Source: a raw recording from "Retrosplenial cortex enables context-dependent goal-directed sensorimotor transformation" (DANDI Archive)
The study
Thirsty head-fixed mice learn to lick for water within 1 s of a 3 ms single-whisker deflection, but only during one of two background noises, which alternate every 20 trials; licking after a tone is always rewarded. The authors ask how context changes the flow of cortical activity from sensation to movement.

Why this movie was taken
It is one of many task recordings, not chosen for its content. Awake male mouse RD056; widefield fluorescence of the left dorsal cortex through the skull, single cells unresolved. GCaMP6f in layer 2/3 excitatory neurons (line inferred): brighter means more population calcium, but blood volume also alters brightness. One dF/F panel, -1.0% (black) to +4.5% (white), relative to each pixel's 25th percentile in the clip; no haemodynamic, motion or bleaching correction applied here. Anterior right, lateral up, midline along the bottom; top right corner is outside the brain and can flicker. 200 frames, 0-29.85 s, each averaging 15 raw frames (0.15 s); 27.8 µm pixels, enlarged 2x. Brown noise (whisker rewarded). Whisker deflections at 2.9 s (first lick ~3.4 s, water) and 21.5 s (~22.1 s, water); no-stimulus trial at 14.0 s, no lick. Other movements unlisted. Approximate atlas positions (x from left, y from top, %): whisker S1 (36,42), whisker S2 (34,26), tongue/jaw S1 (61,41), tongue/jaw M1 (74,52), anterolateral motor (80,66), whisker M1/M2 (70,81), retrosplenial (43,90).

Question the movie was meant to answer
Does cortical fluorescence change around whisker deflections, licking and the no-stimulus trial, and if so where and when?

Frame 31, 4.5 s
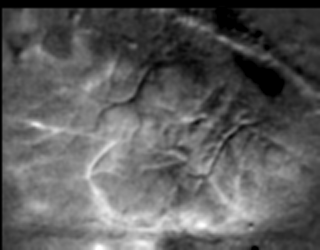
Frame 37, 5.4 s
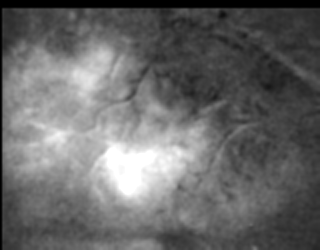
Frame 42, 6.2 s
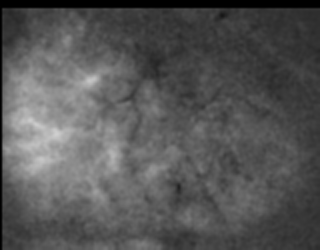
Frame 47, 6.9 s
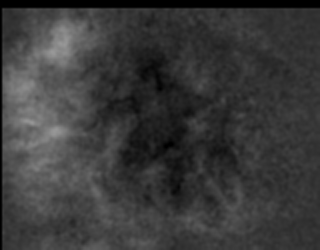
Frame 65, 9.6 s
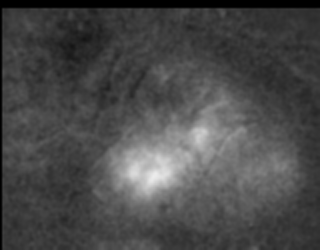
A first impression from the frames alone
A saturating limb/trunk event follows both rewards at nearly the same delay, as the held brain shift changes. Seen: medial S1 first darkens inside its vessel loop (4.5 and 22.8 s). It then reaches the display ceiling at 5.3-5.7 s and 23.9 s, about 1.8-2.3 s after the first licks (~3.4 and ~22.1 s), with an S2-side patch in both trials. The vessel-edge pattern held since the cue weakens just before (5.1, 22.9 s), and a different edge pattern accompanies the event (5.4, 23.9 s). Most unprompted medial S1 events stay lower (9.6, 12.0, 13.4, 14.6 s), although 27.8 s is also intense. Inference: drinking may end in a stereotyped posture reset, push or grooming movement that drives limb and trunk S1. These events may thus belong to the reward sequence rather than being unprompted. Two trials cannot exclude coincidence.

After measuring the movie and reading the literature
Body-area brain pattern follows drinking in one mouse
In one mouse, a similar pattern centred on the cortex that probably represents the trunk and legs appeared one to two seconds after the first lick in all five rewarded trials seen, but it was unusually bright in only two of them, and what causes it is untested.

Two things must be said first. The test that would settle this, aligning the signal to the last lick with limbs and posture scored, could not be run: the files hold no such data, and this mouse has no unrewarded lick in its clips. And the claim of a regular, large event failed: medial somatosensory cortex was exceptionally bright 1.5-2.5 s after the first lick in 2 of 5 rewarded hits of this mouse and ordinary in 3 of 5.

What is seen in the main movie is real. After both hits a filled patch of medial S1, probably trunk and hindlimb, brightens when the tongue-jaw response has ended. It peaks at 5.7 and 23.85 s. These are the two largest medial peaks, although the second only just exceeds the cue response and an unprompted peak. The held brain shift lets go at each onset and partly reverses. Only the first event saturates widely, the patch beside S2 is strong only in the first, the preceding darkening is decay, and onsets differ by more than half a second.

The spatial pattern repeats better than the brightness. A map from the main movie's two hits, applied to this mouse's other recording, has its three best matches once after each of three first licks, 0.95-2.0 s later (p = 0.045). The reverse also works. Leaving out each hit gives r = 0.85-0.94 in 5 of 5. None of 13 unprompted face-area peaks is followed by a match above 0.80, though whether those were licks is unknown. But the result depends on choices: a strict 1.5-2.5 s window gives p = 0.12-0.155, and a smaller box no longer ranks all three hits on top.

Part of the pattern is face cortex falling. Absolute medial S1 over the five hits gives p = 0.16. GFP mice also darken over the face area, and a partialled component is positive in them, so blood or movement may contribute. The fast rise and fall of the two bright events favour calcium there. Baseline choice did not create the match, and frame averaging only limits timing; clipping hides the first peak's true size, and two 30 s excerpts keep the count small.

That the pattern belongs to the hit sequence in RD056 is about 60% likely. That body movement causes it is inferred. It was not clear in another rewarded GCaMP mouse or in two GFP mice. In the passages read, the source paper, which focuses on the first 120 ms after stimuli, does not describe it. The nearest opened work, PMC7332290, already ties licking bouts to hindlimb movement and hindlimb-cortex signals. What remains new is one mouse's map and order.

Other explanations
1. Chance overlap with frequent unprompted medial events (about 15%). For: 16 medial peaks in 30 s; amplitude ordinary in 3 of 5 hits; the strict 1.5-2.5 s window fails (p = 0.12-0.155); five hits in one mouse. Against: the map differs from the mean unprompted map and transfers between recordings.

2. Residual: face and whisker cortex fall or are darkened by blood, leaving medial S1 relatively bright (about 17% as main cause, probably part of the second-movie pattern). For: face fall after licks in RD056 (p = 0.022) and GFP (p = 0.009); GFP contrast p = 0.046; partialled component positive in GFP; in the second movie medial S1 in the larger box mostly falls after hits 2 and 3. Against: absolute rises of 2-3% after both main-movie hits; local posterior-medial rises in the second movie are smaller (hit 3: 1.73 to 2.34%); the raw map does not occur after licks in GFP (medial-box p = 0.42-0.80).

3. Brain-shift artefact (about 5%). For: release of the shift coincides with event onset in both main-movie hits. Against: filled patches rather than edges; correlation with shift 0.28 and -0.10; the second movie shows the map with small shifts (0.1-0.2). No motion-corrected data were available.

4. Reward or outcome signal rather than movement, or any other consequence of a hit. Part of the 60% for a hit-linked pattern; not separable here, because RD056 has only rewarded whisker hits.

5. Processing. Averaging 15 raw frames (0.15 s) limits timing but does not create an event. Ceiling clipping hides the true peak and shape at 5.3-5.8 s. Subtracting each clip's 25th percentile could alter map correlation, but 25th-percentile, median and mean baselines give medial-box p = 0.03-0.045. The excerpt of two 30 s clips limits the count and cannot show how often the pattern occurs in the session.

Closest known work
Nearest: PMC7332290 (opened; eLife 2020, home-cage head-fixed licking task). Same: widefield GCaMP; licking bouts come with large body movements including hindlimbs; hindlimb-cortex signal correlates with leg movement across 13 mice. Differs: in the passages read, no separate pattern after the first lick with face cortex falling and a posterior-medial S1 map. What is left as new is only that map and its order in one mouse, 5 hits, without movement measured.

PMC8285666 (opened; Neuron 2021, delayed whisker-lick task). Same: limb/trunk areas active around licking, orofacial decreases, tdTomato controls. Differs: the limb/trunk rise described is before licking, and delay activity is largely explained by preparatory movement.

PMC9671502 (abstract only): self-initiated water-rewarded lever pull; not post-drinking as far as the abstract shows.

PMC12779545 and PMC11016285 (abstracts only): movement-related activity across the brain, and uninstructed movements predicting decision dynamics; background.

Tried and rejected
- Amplitude repeat in the second movie of this mouse: 0 of 3 hits.
- Strict 1.5-2.5 s window for the map: p = 0.12-0.155 by circular shift; 0.5-2.5 s: p = 0.03-0.17.
- Smaller medial box: p = 0.03 for 1-2.5 s but hit 2 no longer a top match. Whole field, median baseline: p = 0.11.
- Independent random windows give lower p (0.005 for medial box, 1-2.5 s) but ignore trial spacing, so not relied on.
- Other animals: RD054 medial box p = 0.04, but its matches are about 0.5-0.6 and its best lie elsewhere; whole field p = 0.27. RD049 after an unrewarded lick p = 0.8-0.9. GFP p = 0.15-0.8.
- Component orthogonal to cue and unprompted maps: p = 0.075 in RD056, 0.025-0.05 in GFP; not specific.
- Patch beside S2 as consistent partner: rejected, 1 of 2 main-movie hits.
- Shift as cause of brightness: low correlation.
- After the no-stimulus trial the map reaches only 0.60.
- Whether the unprompted 27 s event is a lick bout: untestable; the map does not follow it (-0.44).

